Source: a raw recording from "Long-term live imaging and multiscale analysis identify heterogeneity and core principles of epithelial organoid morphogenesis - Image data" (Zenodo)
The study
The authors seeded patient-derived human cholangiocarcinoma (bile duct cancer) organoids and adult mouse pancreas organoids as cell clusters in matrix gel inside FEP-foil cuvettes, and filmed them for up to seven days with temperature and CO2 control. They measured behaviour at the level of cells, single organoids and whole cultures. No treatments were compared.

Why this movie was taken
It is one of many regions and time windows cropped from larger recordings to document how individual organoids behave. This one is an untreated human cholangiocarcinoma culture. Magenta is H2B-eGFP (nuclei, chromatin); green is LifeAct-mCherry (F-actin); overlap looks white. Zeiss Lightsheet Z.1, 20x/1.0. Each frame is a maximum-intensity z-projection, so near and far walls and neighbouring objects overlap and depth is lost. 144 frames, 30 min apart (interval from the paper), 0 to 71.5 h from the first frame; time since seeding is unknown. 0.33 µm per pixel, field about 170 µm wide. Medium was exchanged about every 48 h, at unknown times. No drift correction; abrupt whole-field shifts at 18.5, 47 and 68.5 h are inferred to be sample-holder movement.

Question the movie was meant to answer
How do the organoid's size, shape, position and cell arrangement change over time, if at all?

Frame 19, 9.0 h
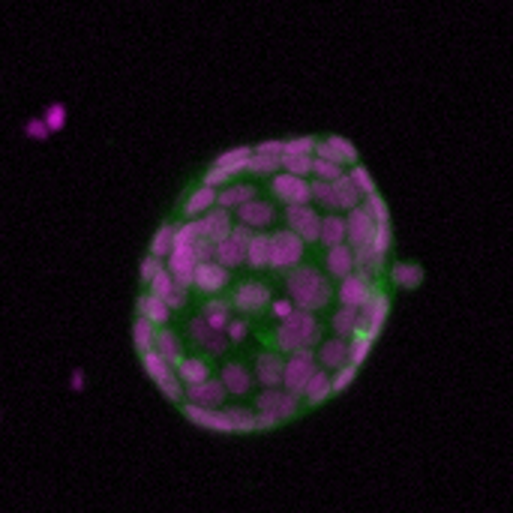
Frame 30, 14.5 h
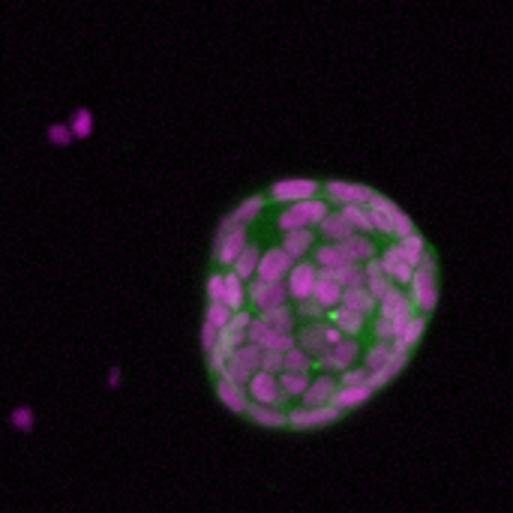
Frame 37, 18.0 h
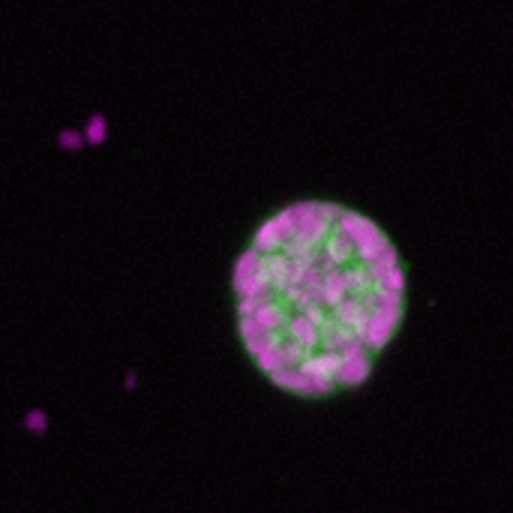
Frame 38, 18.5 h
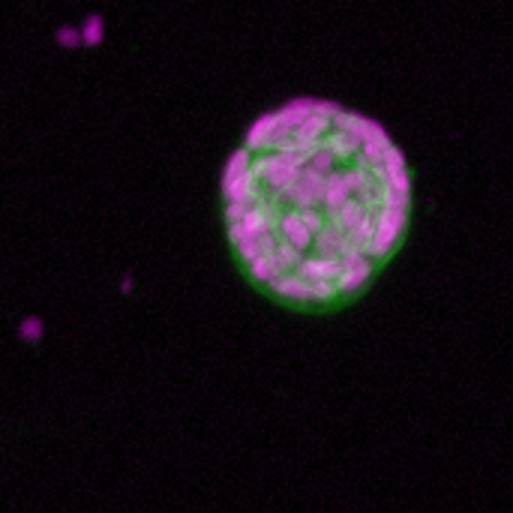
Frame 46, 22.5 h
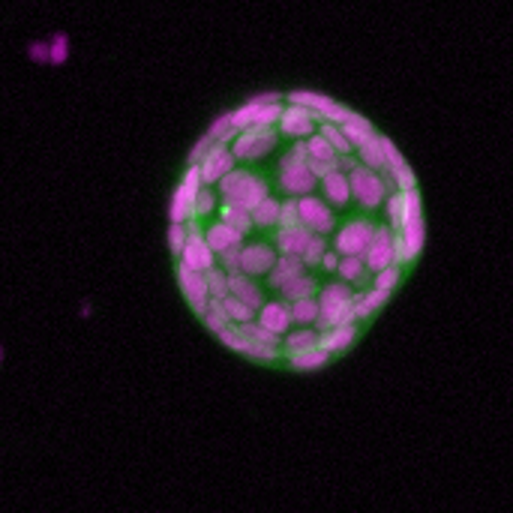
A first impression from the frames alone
The organoid may ratchet through the gel by inflating toward one side and recoiling from the other. Seen, from approximate contact-sheet measurements relative to the detached pair: in the first inflation (4 to 9 h) the flank far from the pair advances roughly 20 µm and the near flank about 7 µm. In the collapse to 16 h the near flank retracts roughly 20 µm and the far flank only about 5 µm. The second cycle repeats this bias more weakly, and the third inflation begins the same way. The compact body ends each of the first two cycles farther from the pair, by roughly 10 to 15 µm. Inference: alternating inflation and asymmetric recoil could move an epithelial cyst without crawling, because one side grips or is retained while the other lets go. The pair itself shifts as the gel deforms, so comparisons between compact states are the most trustworthy.

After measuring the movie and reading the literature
Inflating organoid shifts sideways, but not by ratcheting
One hollow bile-duct-cancer organoid ended each of two swell-and-collapse cycles about 10 micrometres or more from its previous place relative to nearby debris, but in neither collapse did it recoil more from the near side than the far side, so the proposed ratchet is not supported.

The tests that would establish a ratchet cannot be run here: no beads, no depth and no control of lumen volume. The test that can be run, direction of recoil, came out against it in 2 of 2 collapses.

What is seen is a net displacement. Against debris, one organoid shifted about 12.6 um (pair) to 16 um (fragment) over cycle 1 at matched size, and about 10-11 um over cycle 2, when the body had also grown. Rightward movement repeats; vertical movement reverses, so the path bends by about 60 degrees. In a long compact rest the field drifted almost 10 um, but the organoid moved only about 2.5 um relative to debris and did not gain rightward. Extrapolating the debris strain to the organoid leaves about 13.6 and 9.6 um, so a uniform gel strain is not enough, although every reference lies on one side.

The time course separates three steps. Inflation is biased in 2 of 2 cycles: right and lower edges advance about twice as far as left edges. In the inflated plateau the cyst shifts about 9 um, then 5.5 um. The collapse adds no forward movement: the far flank retracts more than the near one, 17.7 against 8.7 um and 11.2 against 4.0 um, with the first nearly concentric after correction. The first reader's apparent near-side recoil came from joining plateau and collapse.

Movement was faster while inflated (1.6 um/h) than compact (0.5-0.6 um/h) in this organoid, though the windows overlap and few are compact. It is not a rule: in hCCAO_03 the compact, rounding body moved about 5-6 um in its first half hour and about 3 um in the next two hours. Once inflated it shifted 7-8 um down at matched area relative to two usable references. A third reference that I used earlier lies inside the organoid and is withdrawn; one of the two left is intermittently overlapped.

Cause is untested. Uneven yielding of gel plus collective migration or rotation fits best. A sliding actin spot suits rotation but may be lumen debris, and patch flow did not settle it. Local gel flow remains possible. The maximum projection, which hides depth and tilt, could produce part of the offset.

The source reports size oscillation, rotation and cluster migration separately. The nearest other paper, on chicken intestinal organoids, already shows hollow organoids moving through Matrigel. What is left is a phase-resolved case in one organoid with two cycles.

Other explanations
1. Non-uniform or plastic gel flow carrying the organoid: about 25%. For: large field drift, A-B change of -4.0 um in cycle 1, C shift at the 18.5 h holder movement, strains of about 2-3% in cycle 2, references on one side. Against: extrapolated strain leaves 13.6 and 9.6 um; a non-linear gradient near the organoid is not excluded.

2. Ratchet proper (biased inflation with oppositely biased recoil): about 7%. For: biased inflation and retained offset, 2 of 2 cycles. Against: 0 of 2 collapses show the recoil bias; plateau is the largest step in cycle 1; y reverses.

3. Projection, tilt, z motion or shape change: about 13%. The maximum projection could produce part of the offset; matched-area agreement argues against but does not exclude it.

4. Common frame drift or segmentation choice: rejected.

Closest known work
Nearest: PMC6514079 (opened, passages). Same: organoids, some with empty lumens, move through Matrigel and many rotate. Differs: chicken intestine, 10-20 um/h, early migration independent of lumen formation, no inflation-collapse analysis.
PMC7903752 (source, opened, passages). Same: same culture type, size oscillation, rotation, cluster migration. Differs: these are not connected to displacement per cycle.
PMC9395190 (opened, passages): cyclic force dipoles move single cells in 3D; not a lumen cycle.
PMC8115695 (opened, passages): back-and-forth cell motion permanently deforms collagen near mammary branches; not cyst translation.
PMC12859480 (abstract only): spatial displacement as a time-course confounder.
Left as new: a phase-resolved displacement over two inflation-collapse cycles in one organoid.

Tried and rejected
Common drift: rejected by the compact control. Segmentation: six versions agree on net shift. Elastic push on A: up to about 3.7 um per inflation, near zero at matched size. Gel strain: extrapolated, reduces cycle 2 x shift from about 9.3 to 7.6 um but does not remove it; in collapse 1 the same test gives (-8.2,-1.2), i.e. backwards, again against ratchet recoil. Debris U in hCCAO_03: withdrawn. Patch flow: low correlation, walls mixed; bright-spot track lost after about frame 33. Nine searches found no paper on displacement by lumen inflation and collapse; this cannot show absence. Could not be run: 3D tracking, beads on all sides, holding lumen volume constant.

